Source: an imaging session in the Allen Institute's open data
# Deep visual cortex on its first day with eight new pictures

This mouse was an expert at reporting when one picture replaced another, but it had never seen these eight pictures. When a picture first arrived as a change, excitatory neurons deep in its primary visual cortex gave, on average, a roughly ordinary response. The unusual activity came over the next few seconds, when the population was twice as active as it would later be and some cells climbed to very large responses. The excess had mostly vanished two encounters later.

The animal then supplied a second experiment of its own. After sitting for 41 minutes it began to run, and kept running for most of the remaining 19. The cells now identified the pictures almost perfectly, yet the mouse got no better at its task. What did go with better detection was how long a picture had been away. Both the cortex and the mouse responded less to a picture seen within the last half minute.

## The circuit and the experiment

The cells lay 375 µm below the surface of primary visual cortex (V1), nominally in upper layer 5. This layer is known to combine input from the thalamus and the overlying cortex and to send the result to other cortical areas, the striatum and the midbrain. The neurons, in a male mouse about 16 weeks old, carried the calcium indicator GCaMP6f and were imaged 31 times a second. There were 180 of them, leaving out likely duplicates and two at the edge of the field.

A picture flashed for 250 ms every 750 ms and repeated until another replaced it. Licking after a change earned water, and licking early postponed the change. I call one unbroken run of a picture an encounter; a typical one lasted 13 seconds. The hour held 221 changes, and 138 flashes were left out without warning.

"Activity" below means the summed size of calcium events in the 0.4 seconds or so after a flash begins. It reflects bursts better than single spikes. The neuropil, the mesh of axons and dendrites between the cell bodies, gives a second view of the local circuit.

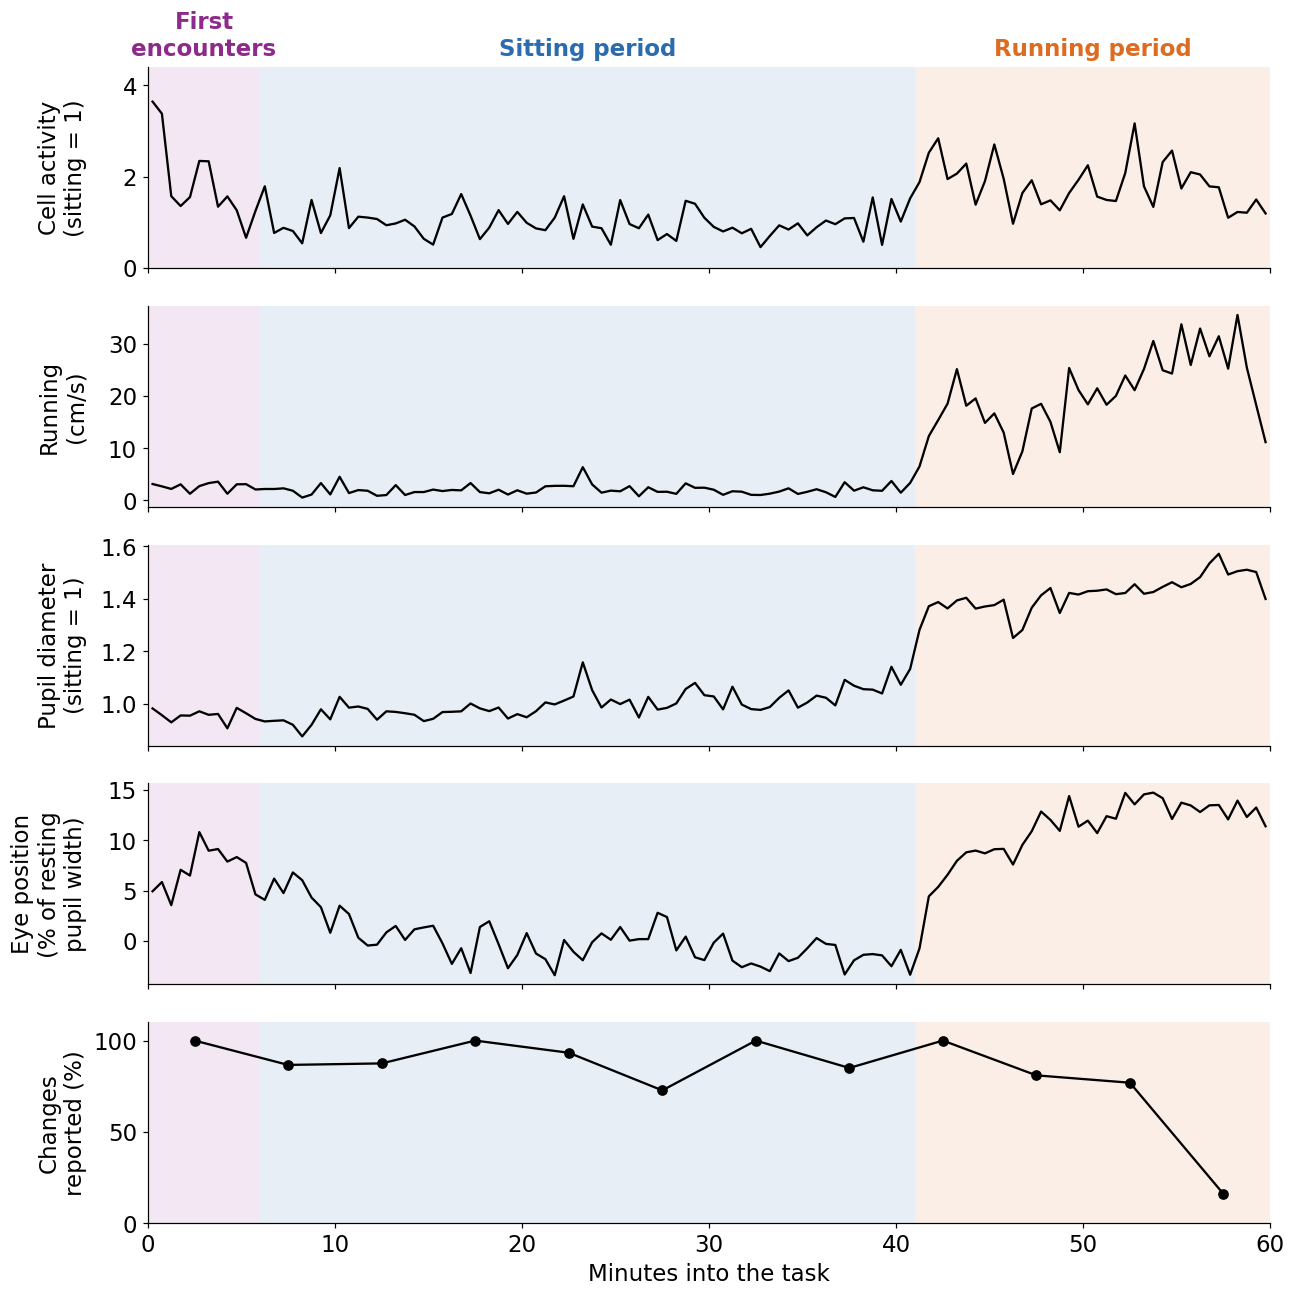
The hour had three parts. All eight pictures appeared within the first six minutes. In the sitting period, minutes 6 to 41, the mouse averaged 2 cm/s, mostly in short bouts of stepping. In the running period it averaged about 20 cm/s, and its pupil was 42% wider. At about minute 55 it largely stopped answering.

## 1. Few cells answer any one flash

Activity began to rise about 100 ms after a picture appeared and peaked near 200 ms. Of the 180 cells, 150 distinguished among the pictures better than shuffled encounters would allow. Most did so faintly. Only 46 brightened by more than 5% on average to their best picture, once neuropil light was removed. In the sitting period about seven cells produced an event on a given flash, and the typical selective cell answered only 9% of the flashes of its favourite picture. The busiest tenth of the cells supplied 47% of all activity.

Preferences were intermingled. Cells 20 to 50 µm apart shared a favourite picture 14% of the time, and cells more than 200 µm apart 13% of the time. Neighbours had slightly more similar tuning overall, and their flash-to-flash fluctuations were more correlated (0.054 against 0.029), but both differences nearly vanished once the surrounding neuropil light was removed.

The likely explanation for the sparseness is that many cells receive weak picture-specific input and sit below the threshold for bursting. In such a population a modest change in drive can multiply the visible output.

## 2. New pictures keep the cells active after the first flash

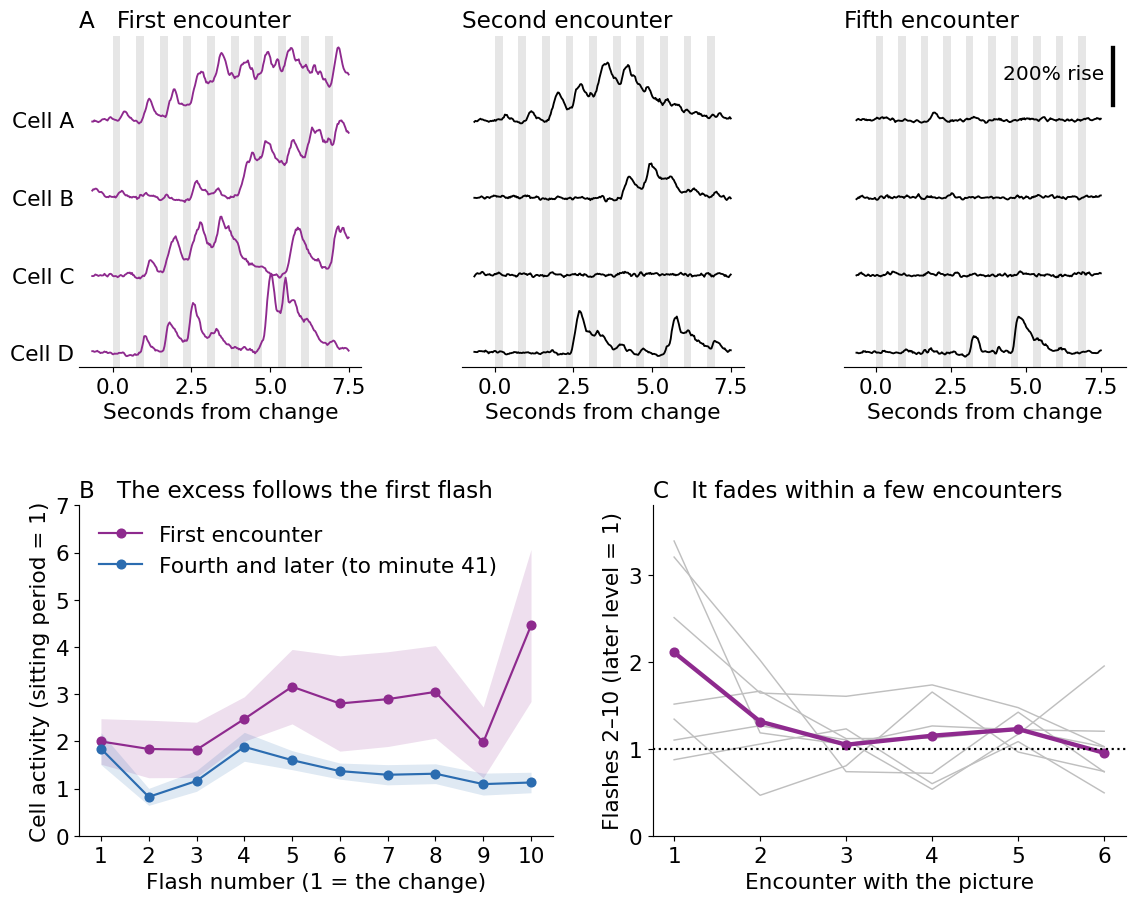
Seven pictures made their debut as a change. The first flash ever seen of these evoked 1.1 times the activity that the same picture evoked as a change later in the sitting period (95% interval 0.7 to 1.7). The eighth opened the task after five minutes of grey screen and drew four times its later response, so I leave it aside. For the seven, flashes two to ten evoked 2.1 times their later level (1.4 to 2.8). That excess shrank to 1.3 times on the second encounter and was essentially gone by the third (panels B and C; grey lines are single pictures). The neuropil showed the same pattern, at 1.1 times for the first flash and 1.4 times for those that followed.

The excess was widespread. About 14 cells produced an event on each of these flashes, against eight later, and six cells in ten were more active than they would later be. Panel A shows four of the most striking, each with its own picture. They barely answered the first flash, then climbed over one to five seconds to fluorescence rises of around 200%. Across the population the excess was already twofold on the second flash, and the later climb coincided with the steps the mouse took after its reward. The mouse reported all seven debuts within 0.36 to 0.46 seconds, so it had decided before the second flash arrived.

Any cells picked for a large response will look weaker next time, but these fell unusually far. The five most active cells of a first encounter kept 24% of their activity three to five encounters later. Cells picked in the same way from later encounters kept 54 to 74%. The ten with the largest excess had not drifted out of view, since all gave large transients in the last third of the task. Nor was the animal visibly more aroused. Its pupil was 5% smaller during first encounters, and the excess was still about 1.8-fold after allowing for running, licking, pupil and eye position.

There are two real limits. With only seven debuts, the contrast between the first flash and the rest is suggestive: it held for six pictures (p = 0.16). Also, time since the task began explains the excess as well as first exposure does, and the picture introduced last, at five minutes, drew no excess from the cells. The circuit may have been reacting to a new set of pictures, or to the start of the task, more than to each picture.

Other work in this task shows that novel pictures drive more activity than familiar ones in layer 2/3. They also excite VIP interneurons, which can release excitatory cells from inhibition (Garrett and colleagues, 2020). My guess is that a release of this kind, or feedback from areas that recognise pictures, keeps deep cells responsive and lets some burst for seconds.

## 3. Each picture leaves a trace that outlasts the pictures after it

A changed picture evoked 2.3 to 2.4 times the activity of the same picture after seven or more repeats, whether the mouse sat or ran. About nine cells in ten leaned this way. In fluorescence with neuropil light removed, the ratio was 1.5 and the share six in ten. This is the familiar adaptation of V1. Less expected was how slowly the cells recovered.

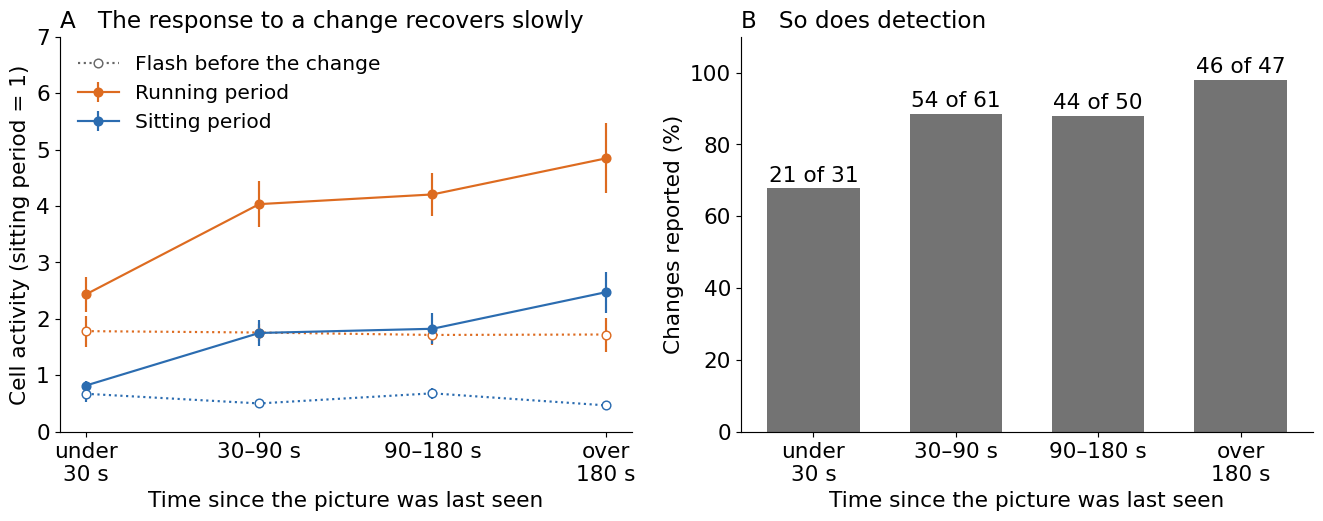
When a picture returned after less than 30 seconds, it evoked 64% of its average change response. After more than three minutes away it evoked 131%. Each tenfold increase in absence raised the response about 1.5-fold (1.2 to 1.8), allowing for picture identity, running, pupil and time since reward. The effect appeared in both periods, in the neuropil, and among rewarded changes alone. Activity on the flash before the change did not depend on the absence (panel A, dotted lines), which argues against a general swing in excitability. In the sitting mouse, a quickly returning picture barely raised activity above the repeats before it, although the neuropil response still doubled. Longer absences also held more intervening pictures, and either could drive the recovery.

Behaviour followed the same course (panel B). Up to minute 55, the mouse caught 68% of changes to a picture seen within 30 seconds, and 98% of changes to one absent for over three minutes. Some pictures were much easier to catch than others, but the trend survived shuffling within each picture and period (p = 0.001). Most quick returns were switches straight back to the previous picture, and without those the behavioural trend was borderline (p = 0.05). Much of the recovery came early: beyond 30 seconds, the further rise was uncertain for both cells and behaviour.

A published model of this task stores the previous picture in depressed synapses that recover with a time constant of 1.5 seconds (Hu and colleagues, 2021). The trace here needs something much slower. Picture-specific repetition effects lasting minutes are known in monkey V1 (Peter and colleagues, 2021). Cells that preferred other pictures showed the slow recovery at least as clearly as those that preferred the returning one. That points to weakened inputs or picture-specific inhibition more than to fatigue in the hardest-working cells. Whether this trace causes the misses is a guess. Single missed changes did not evoke reliably less cell activity than comparable hits, although the neuropil response was smaller.

## 4. A few steps raise activity as much as a sustained run

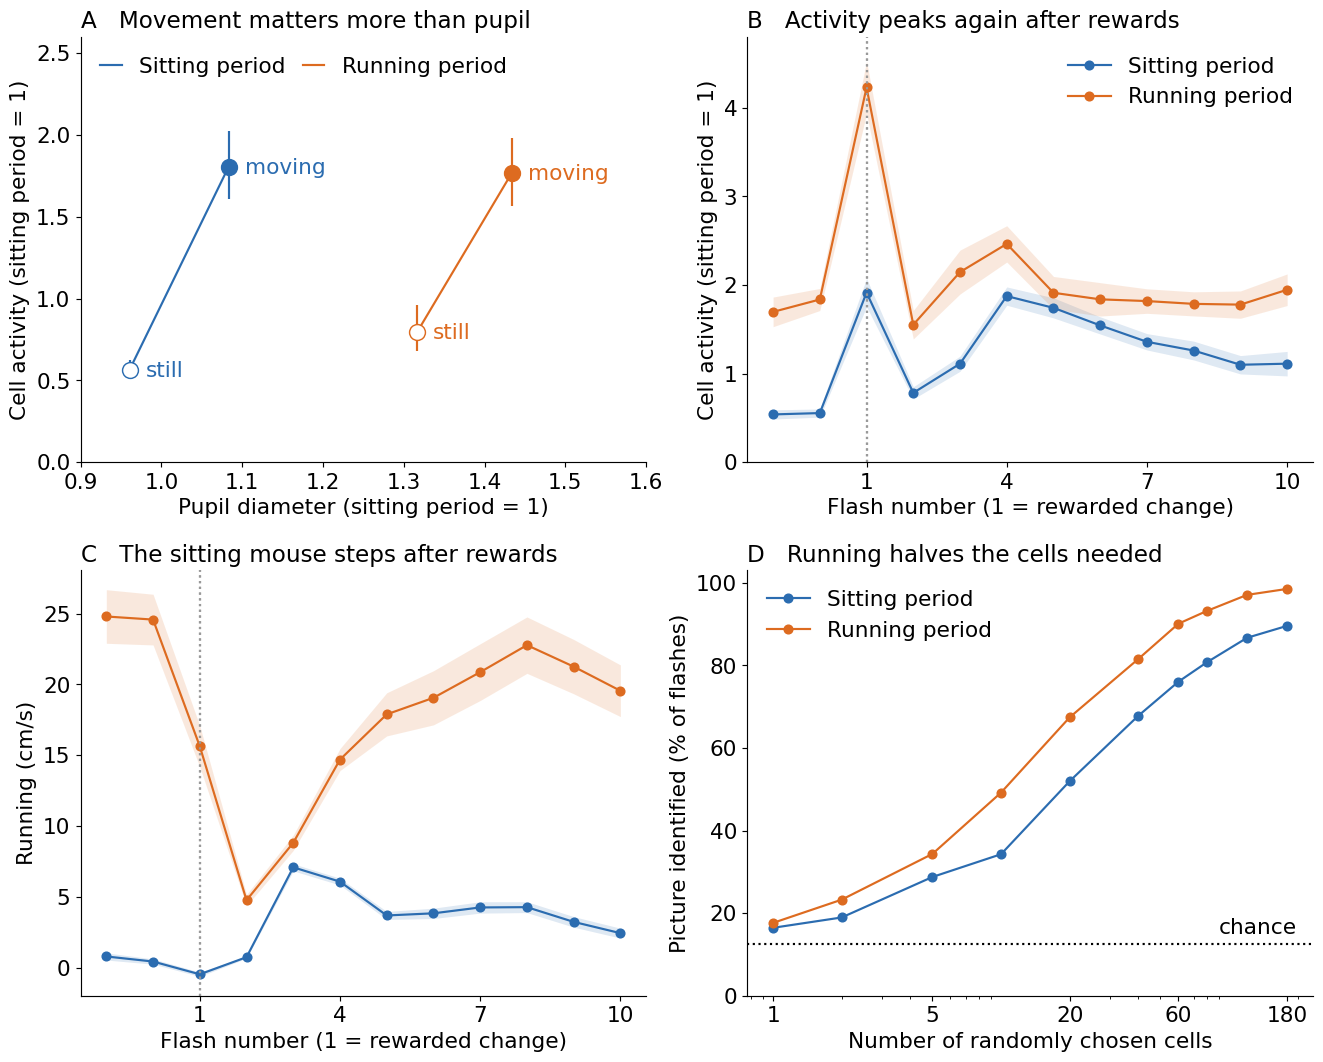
The cells were 1.8 times as active in the running period as in the sitting period. This could have reflected a new state of high arousal, but moment-to-moment movement accounts for most of it (panel A). Within the sitting period, activity on repeated flashes was 3.2 times as high when the mouse moved faster than 5 cm/s as when it was still (2.8 to 3.6). Of the cells, 92% shifted in that direction.

Those brief bouts, averaging 9 cm/s, brought the population to the same level as later running at 26 cm/s. Going faster added nothing in the running period. When the running mouse paused, activity fell by more than half, even though its pupil stayed wider than it was during the earlier stepping. Pupil size had a smaller effect of its own. The movement effect persisted without recent licking and when the brain was steadiest under the microscope.

Much of the extra activity in the running period was not tied to the flashes. Activity rose by about the same amount when a flash was omitted as when it was shown. The cells' flash-locked fluorescence rose only 1.1 to 1.3 times between the periods, and the neuropil's did not rise, although both grew with movement within each period. Sustained running therefore seems to have raised ongoing firing more than the response to each flash.

Movement may also shape what looks like a response to the task (panels B and C). After a reward, the sitting mouse began to drink and about a second later took a few steps. Activity dropped on the second flash, then climbed until the fourth flash evoked 98% as much as the change itself, with nothing new on the screen. After the 12 missed changes of that period the mouse stayed put, and there was no second peak. Nearly every reward brought steps, and faster steps did not bring a larger peak, so the reward itself may contribute. A downstream neuron that merely summed these cells would confuse a new picture with the aftermath of a reward.

Locomotion is well known to amplify V1 responses. Release from inhibition by VIP cells is one proposed route, although several classes of interneuron become more active together during running (Pakan and colleagues, 2016). This session suggests a signal that switches on with movement and saturates at low speed.

## 5. A better picture code did not make a better observer

From one flash, a readout of all 180 cells named the picture correctly 90% of the time in the sitting period and 98.5% of the time in the running period. It was tested on encounters it had not learned from, and chance was 12.5%. Reaching 80% took about 75 randomly chosen cells while the mouse sat and about 37 while it ran (panel D). Eight well-chosen cells reached 75% and 87%.

Removing each cell's surrounding neuropil signal barely changed the accuracy. The improvement was not simply a matter of time, because within the sitting period accuracy rose from 83% on still flashes to 98% on moving ones. Shared fluctuations between cells were also weaker in the running period, with a mean correlation of 0.016 against 0.035. Better decoding during running is known across mouse visual areas and has been attributed to more reliable single cells (Christensen and Pillow, 2022).

The mouse gained nothing obvious. It reported 90% of changes while sitting and 83% while running, up to minute 55, with median reaction times of 379 and 396 ms. Premature licks fell as well, from 18% to 12% of eligible repeats, so it seems to have become more conservative without becoming more sensitive. The running came late, however, when fading thirst could have hidden a benefit.

In the last five minutes it missed 21 of 25 changes. The cells identified the new picture on all 21, and their activity still doubled at the change. It was about a quarter lower than on successful reports while running, but 1.6 times that on successful reports while sitting. The information was present and went unused. By then the mouse had drunk about 1.2 ml, so my guess is satiety acting downstream of V1.

## 6. The cast of cells shifts with time and with the eye

Brief stepping scaled responses and left their pattern across cells and pictures nearly intact. The similarity between still and moving patterns was 0.95, where 1 means identical apart from noise. The two halves of the sitting period were also alike, at 0.92. Between late sitting and the running period, similarity fell to 0.72. Among 90 cells that were selective throughout, 66 kept their favourite picture across the halves of the sitting period, and 52 kept it across the switch to running. The old code remained usable, since a readout trained on the sitting mouse was still 90% correct on the running one.

A shift this large did not need running. The first ten minutes and minutes 30 to 41, both without sustained running, had a similarity of only 0.66. The pattern instead followed the position of the eye, which moved one way early in the hour and back again when running began (first figure). The first ten minutes resembled minutes 41 to 50, at 0.75, somewhat more than they resembled the nearer minutes 30 to 41. Even within the sitting period, two encounters with a picture drew less similar responses when the eye had moved between them.

The likely reason is that V1 cells have receptive fields fixed on the retina, so moving the eye hands each cell a different piece of the picture. Patterns also grew apart with elapsed time, whatever the eye did. That part could be a real change in the circuit or a slow change of focus, since the tissue slid about 40 µm sideways over the hour.

## 7. After a gap, both the cells and the mouse partly mistake a repeat for a change

When a flash was omitted, population activity fell to 42% of that on the preceding flash. Only five cells, about 3%, were reliably more active during omissions than during pictures. Their signals mostly ramped up through the grey interval and dropped once flashes resumed, as expected of cells that each picture inhibits. They need not be signalling a failed prediction.

The flash after the gap evoked about 1.5 times the activity of an ordinary repeat (1.35 to 1.8), allowing for picture, movement and place in the encounter. The neuropil response was 1.4 times as large, and the cells' rebound remained when the mouse did not lick. That is about 40% of the way from a repeat to a real change. The mouse also landed in between. It licked at 37 of 71 such returning flashes (52%), against 15% of ordinary repeats and 88% of changes up to minute 55.

Licking after omissions is known in this task and has been explained by synapses recovering during the gap (Hu and colleagues, 2021). The rebound in these deep cells fits that account, although the mouse could also be reacting to the broken rhythm itself.

## What this says about the circuit

In this one mouse, deep V1 carried the identity of each picture in a sparse set of cells throughout the hour, whether or not the animal used it. The strength of that signal depended on three other things: whether the pictures were in their first minutes of exposure, how recently each had been seen, and whether the legs were moving. Each changed calcium events two- to threefold, and fluorescence somewhat less. Of the three, only recency had a clear counterpart in how many changes the mouse caught.

My reading, which this session cannot prove, is that the areas receiving this output look for a jump above its recent level. They would then discount the steady rise that comes with a long run, but would be misled when a recently seen picture came back too quietly or a repeat rebounded after a gap. A sudden bout of stepping might mislead them too: in the sitting period, premature licks were about three times as common during steps as during stillness.

